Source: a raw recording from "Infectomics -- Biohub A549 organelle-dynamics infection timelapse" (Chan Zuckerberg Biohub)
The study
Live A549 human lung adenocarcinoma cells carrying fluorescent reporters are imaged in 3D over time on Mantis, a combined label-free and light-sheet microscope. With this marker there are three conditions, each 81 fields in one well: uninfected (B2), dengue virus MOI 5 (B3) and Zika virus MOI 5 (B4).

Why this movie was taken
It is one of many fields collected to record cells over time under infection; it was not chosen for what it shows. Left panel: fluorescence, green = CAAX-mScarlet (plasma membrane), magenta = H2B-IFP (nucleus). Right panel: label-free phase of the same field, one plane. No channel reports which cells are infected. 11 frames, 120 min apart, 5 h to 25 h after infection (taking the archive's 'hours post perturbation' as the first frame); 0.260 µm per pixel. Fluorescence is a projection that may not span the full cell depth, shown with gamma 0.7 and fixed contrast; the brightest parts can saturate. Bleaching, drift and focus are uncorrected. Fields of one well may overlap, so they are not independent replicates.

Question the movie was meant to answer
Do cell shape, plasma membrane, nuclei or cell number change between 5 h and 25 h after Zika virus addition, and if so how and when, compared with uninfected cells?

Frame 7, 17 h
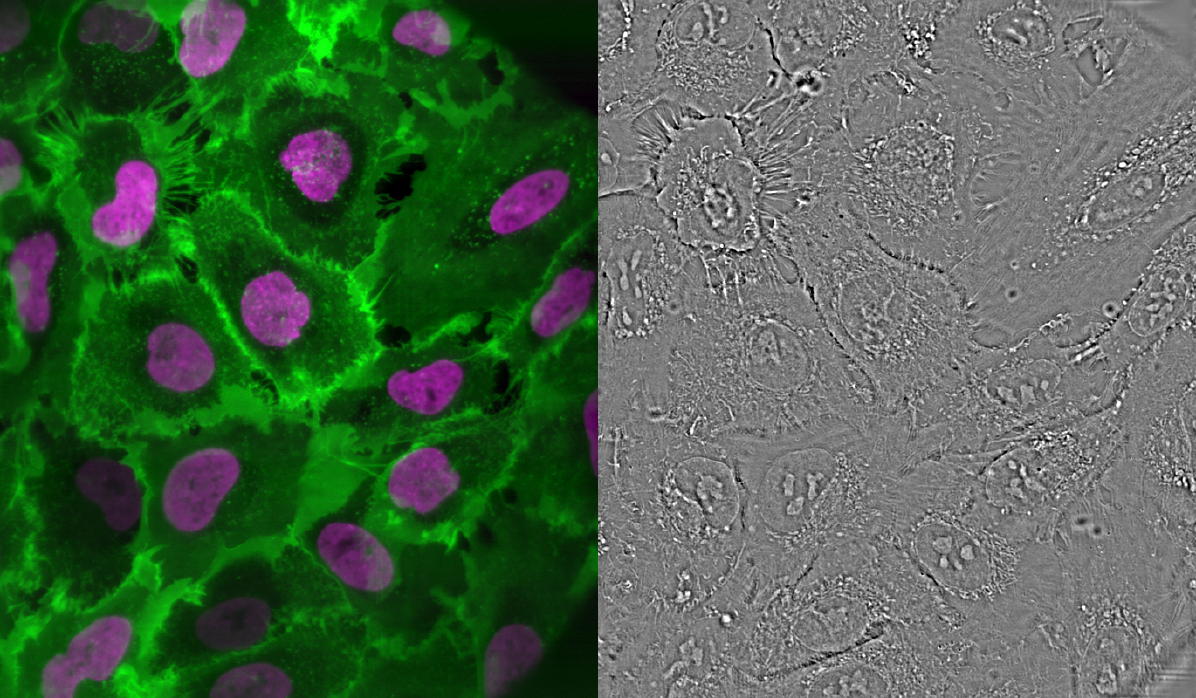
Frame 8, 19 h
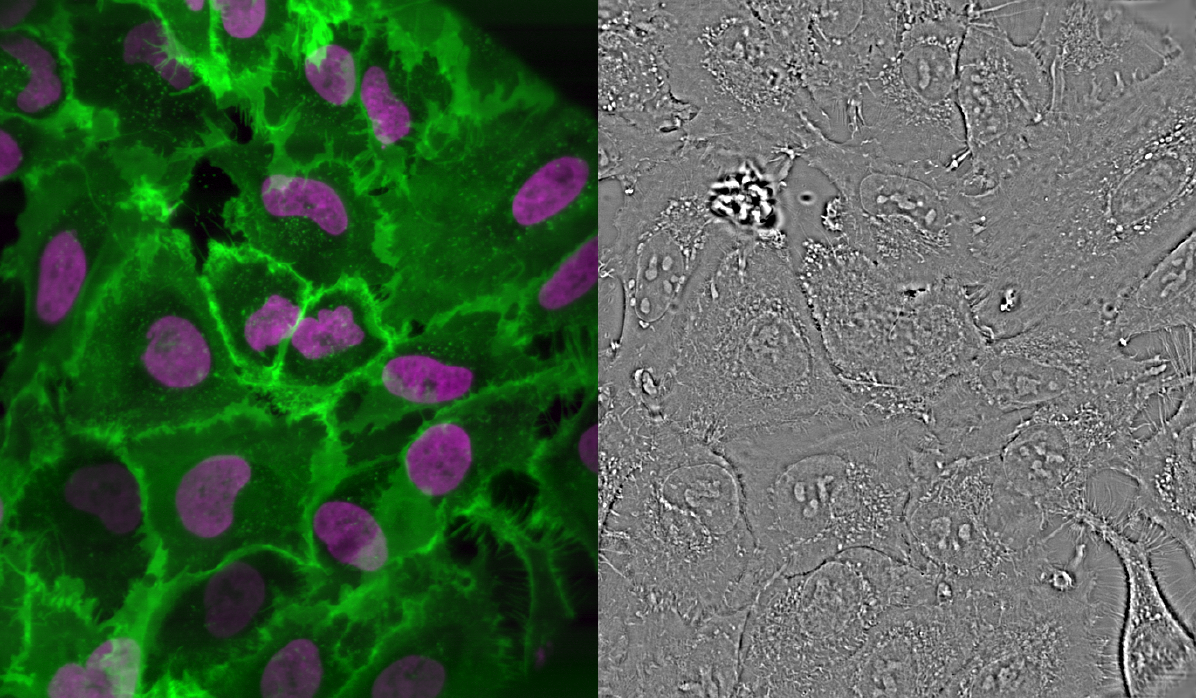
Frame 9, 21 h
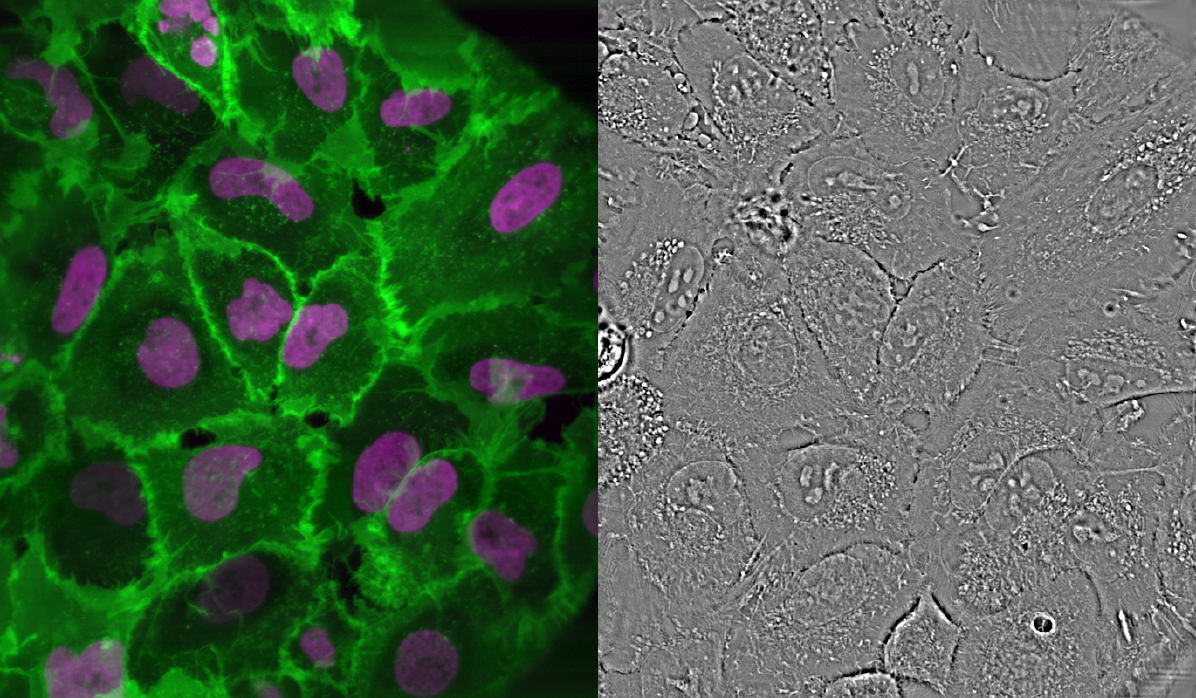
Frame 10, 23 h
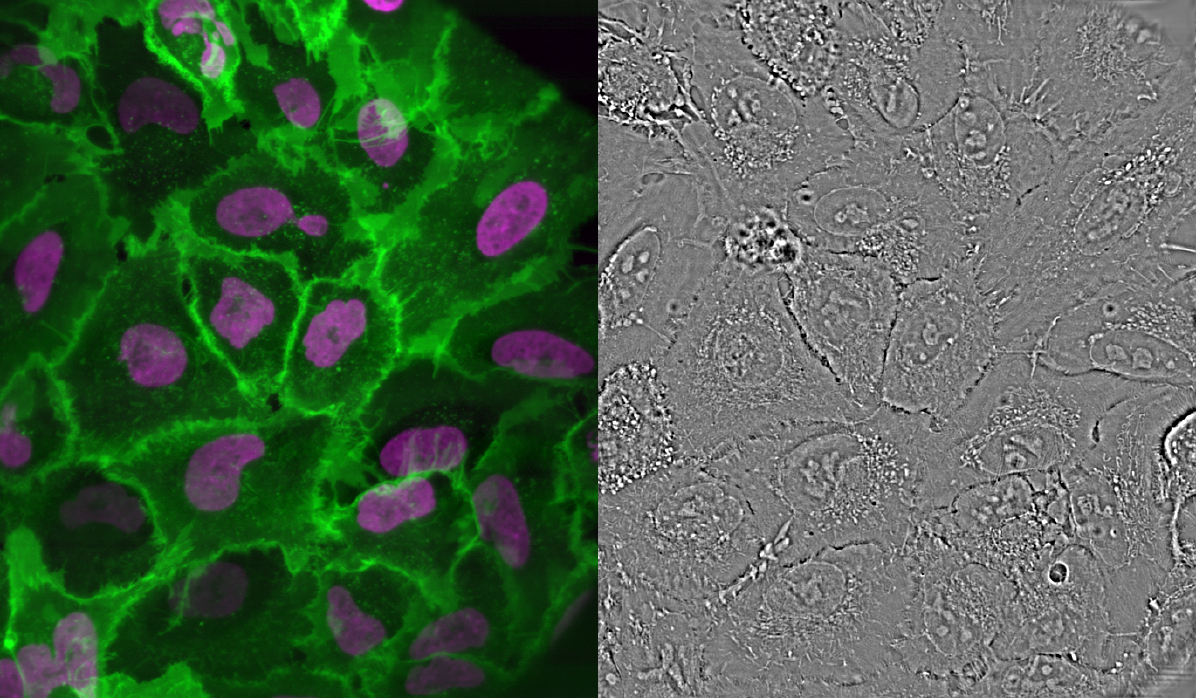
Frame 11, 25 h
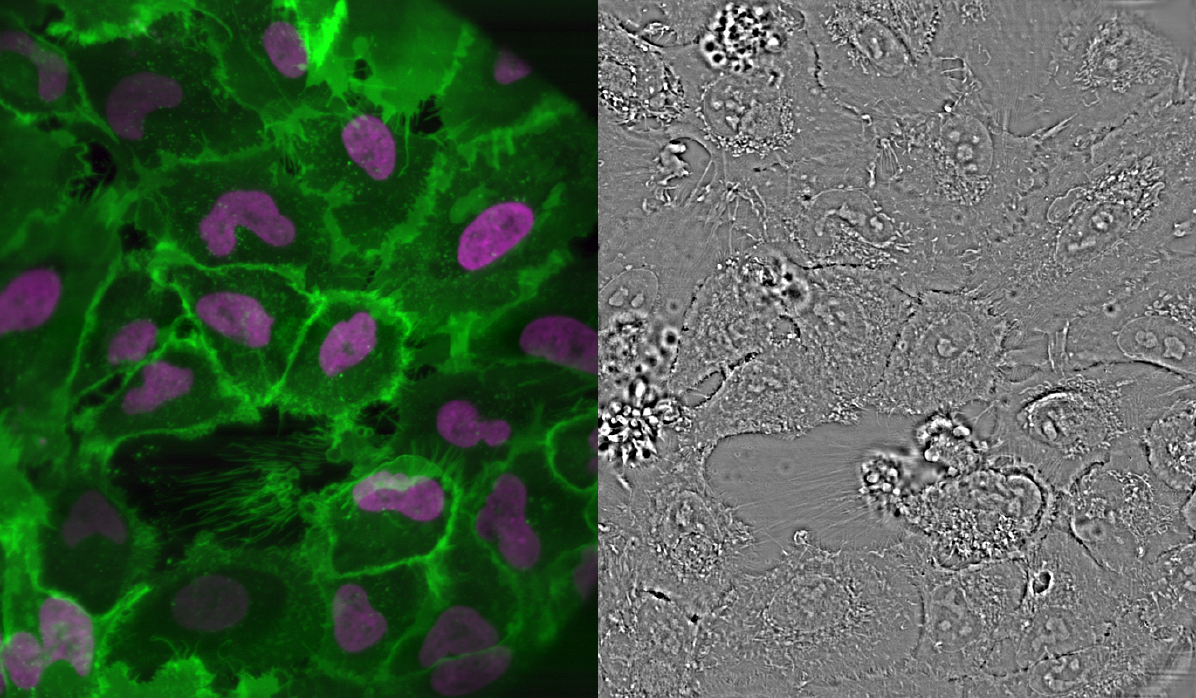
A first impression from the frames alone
A crescent nucleus keeps its concavity around a rounded, granule-ringed patch of cytoplasm. Seen: this dim nucleus is curved at 21-25 h, and the notes describe a rounded, granule-ringed cytoplasmic patch in its hollow at 23 h. Its curve lasts, unlike the changing horseshoe nucleus nearby. Established knowledge: the work cited in the notes links compact Zika viroplasm by 24 h to bean-shaped nuclei. Inference: this is the best candidate here for a label-free sign of infection, with the granules perhaps organelles displaced around the viroplasm. The three-field counts support a rise in indented nuclei with Zika, but uninfected fields started with more, so baseline differences weaken the comparison.

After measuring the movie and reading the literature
Dented nucleus cradles a granule-ringed patch in Zika-exposed cell
In one lung cancer cell, late after Zika virus was added, the nucleus grew more dented around a round patch of cytoplasm edged with granules; it resembles the known Zika 'viroplasm beside a bean-shaped nucleus', but no stain shows the cell is infected and an automatic ring measure did not separate Zika from uninfected fields.

Two limits come first. No channel shows which cells are infected, so the test that matters, staining this cell for dsRNA, NS3 and ER, cannot be run. And an automatic ring measure did not separate Zika from uninfected fields.

What is seen is one cell at the upper left. Its nucleus bends around a round patch of cytoplasm edged by bright granules. The fluorescence outline and the phase image agree. The dent is 2.3 um deep at 19 h, 2.5 at 21 h, 2.7 at 23 h and 3.7 at 25 h; the nucleus was already mildly indented at 15-17 h, and equally dim. Phase texture measured outward from the patch is low, rises at about 5-9 um and falls again at 23 and 25 h, but not clearly at 21 h. An automatic search over all nuclei ranks this cell 2nd of 84 at 25 h and finds the same spot; at 23 h it picks another place. A projection of H2B over a single phase plane could blur the patch's edge, but hardly a deepening dent in both channels.

Whether it repeats is less certain. In shuffled crops at 23 h, indented nuclei were scored in 12 of 43 nuclei from three Zika fields and 2 of 40 from three uninfected fields; a patch in the hollow in 6 of 43 and 0 of 40. At 7 h indented nuclei were 4 of 31 and 5 of 30, so the difference in dents appears late by this scoring. But five of the six patches are in the main field, leaving 1 of 25 elsewhere; the labelled 25 h frames had been seen first; each condition is one well; and the automatic ring score shows no difference at 7, 23 or 25 h (p=0.24, 0.31, 0.73). Automatic solidity agrees late, yet leans the other way at 5-7 h. The dents are the firmer half; the ringed patch as a sign of infection is not established. Dengue was not opened.

The best explanation for this cell, at about 65%, is the Zika viroplasm. In SNB-19 cells the nucleus is typically bean-like beside it, with mature viroplasms in 79% of infected cells at 24 h. About 80% of Zika-infected A549 cells have one-sided replication vesicles by then. Position, size and timing fit. That the patch is ER, holds virus or pushes on the nucleus is inferred. The granules are unidentified; A549 work on a related virus reports mitochondria gathering at the vesicles rather than leaving them. An ordinary centrosome/Golgi hollow in an already dented nucleus is the main rival.

The record has no paper and describes none of this. The biology is known; only the unstained time course in a living A549 cell would be new.

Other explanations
(1) Ordinary centrosome/Golgi hollow in a dented A549 nucleus, about 23%. For: indented nuclei occur at 7 h in both wells (9/61); the target is mildly concave by 15 h; automatic ring scores are as high around some uninfected nuclei. Against: 0/40 uninfected nuclei scored by eye as patch-in-hollow at 23 h; the dent deepens late. (2) Stress or dying-neighbour morphology not specific to replication, about 10%. For: rounded dead cells gather in the field by 25 h and a fragmented neighbour touches this cell at 21-23 h. Against: the target stays spread with clear nucleoli, and the hollow faces away from that neighbour at 23 h. An aggresome would overlap with the Zika compartment (PMC13288479). (3) Imaging artefact, about 2%. The H2B outline is a projection and the phase is a single plane, so part of the nucleus above or below the plane could hide or mimic a patch edge; projection cannot easily make a deepening dent seen in both channels over consecutive frames. No averaging is involved, but 2 h sampling hides how the ring forms.

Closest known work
Nearest: PMC8699624 (opened, passages): Zika in SNB-19 glioma cells, toroidal viroplasm with the nucleus 'typically distorted into a concave bean-like shape' beside it; 79% of infected cells at 24 h, 23% at 12 h. Same geometry and timing; differs in cell line, stains and mostly fixed cells. What is left as new: only the unstained view and the few-hour time course in one A549 cell. PMC13288479 (opened, passages): about 80% one-sided replication vesicles in Zika-infected A549 at 24 h; same cell line, stained. It reports mitochondria condensing onto the vesicles by 30 h (passage seen concerns WNV), which goes against granules simply being displaced to a rim; no nuclear dent in the passages read. PMC10754076 (opened, passages): live ER imaging, perinuclear compartments of 50-300 um2; ER-labelled. PMC7708840 (opened, passages): crescent of dense ER around a dsRNA-rich region in U87. PMC13517270 (opened in part): NS3 alone makes a similar structure. PMC10766649 (opened, keyword passages): no nuclear-shape hit. PMC11891074 (opened, passages): review of cytoskeletal cages. PMC11496782 (abstract only): label-free phase imaging of virus-infected cells in general.

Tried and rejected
Automatic ring score (rim texture over core and surround, best position near each nucleus): finds the target at 25 h (2nd of 84) but does not separate Zika from uninfected at 7, 23 or 25 h. Taking the best of many positions makes it noisy and it does not require a hollow, so it weakens rather than disproves the by-eye difference. Automatic solidity: fraction below 0.90 at 21-25 h 0.29, 0.20, 0.15 (Zika) against 0.10, 0.00, 0.03 (uninfected), same direction as the eye scores; but touching pairs merge into false concave objects, and the fraction deeper than 2.5 um overlaps (0.31, 0.20, 0.15 against 0.10, 0.18, 0.03). Higher uninfected baseline: not found by crop scoring at 7 h (4/31 against 5/30), but automatic solidity at 5-7 h does read higher in uninfected fields (0.10-0.12 against 0.00), so it depends on the method. H2B dimming as a sign of infection: rejected, level flat from 15 h. Automatic tracks of other cells jump between nuclei and are not used. Crop scoring was only partly blind: the labelled 25 h frames had been seen first. Touching pairs stayed in the denominators.

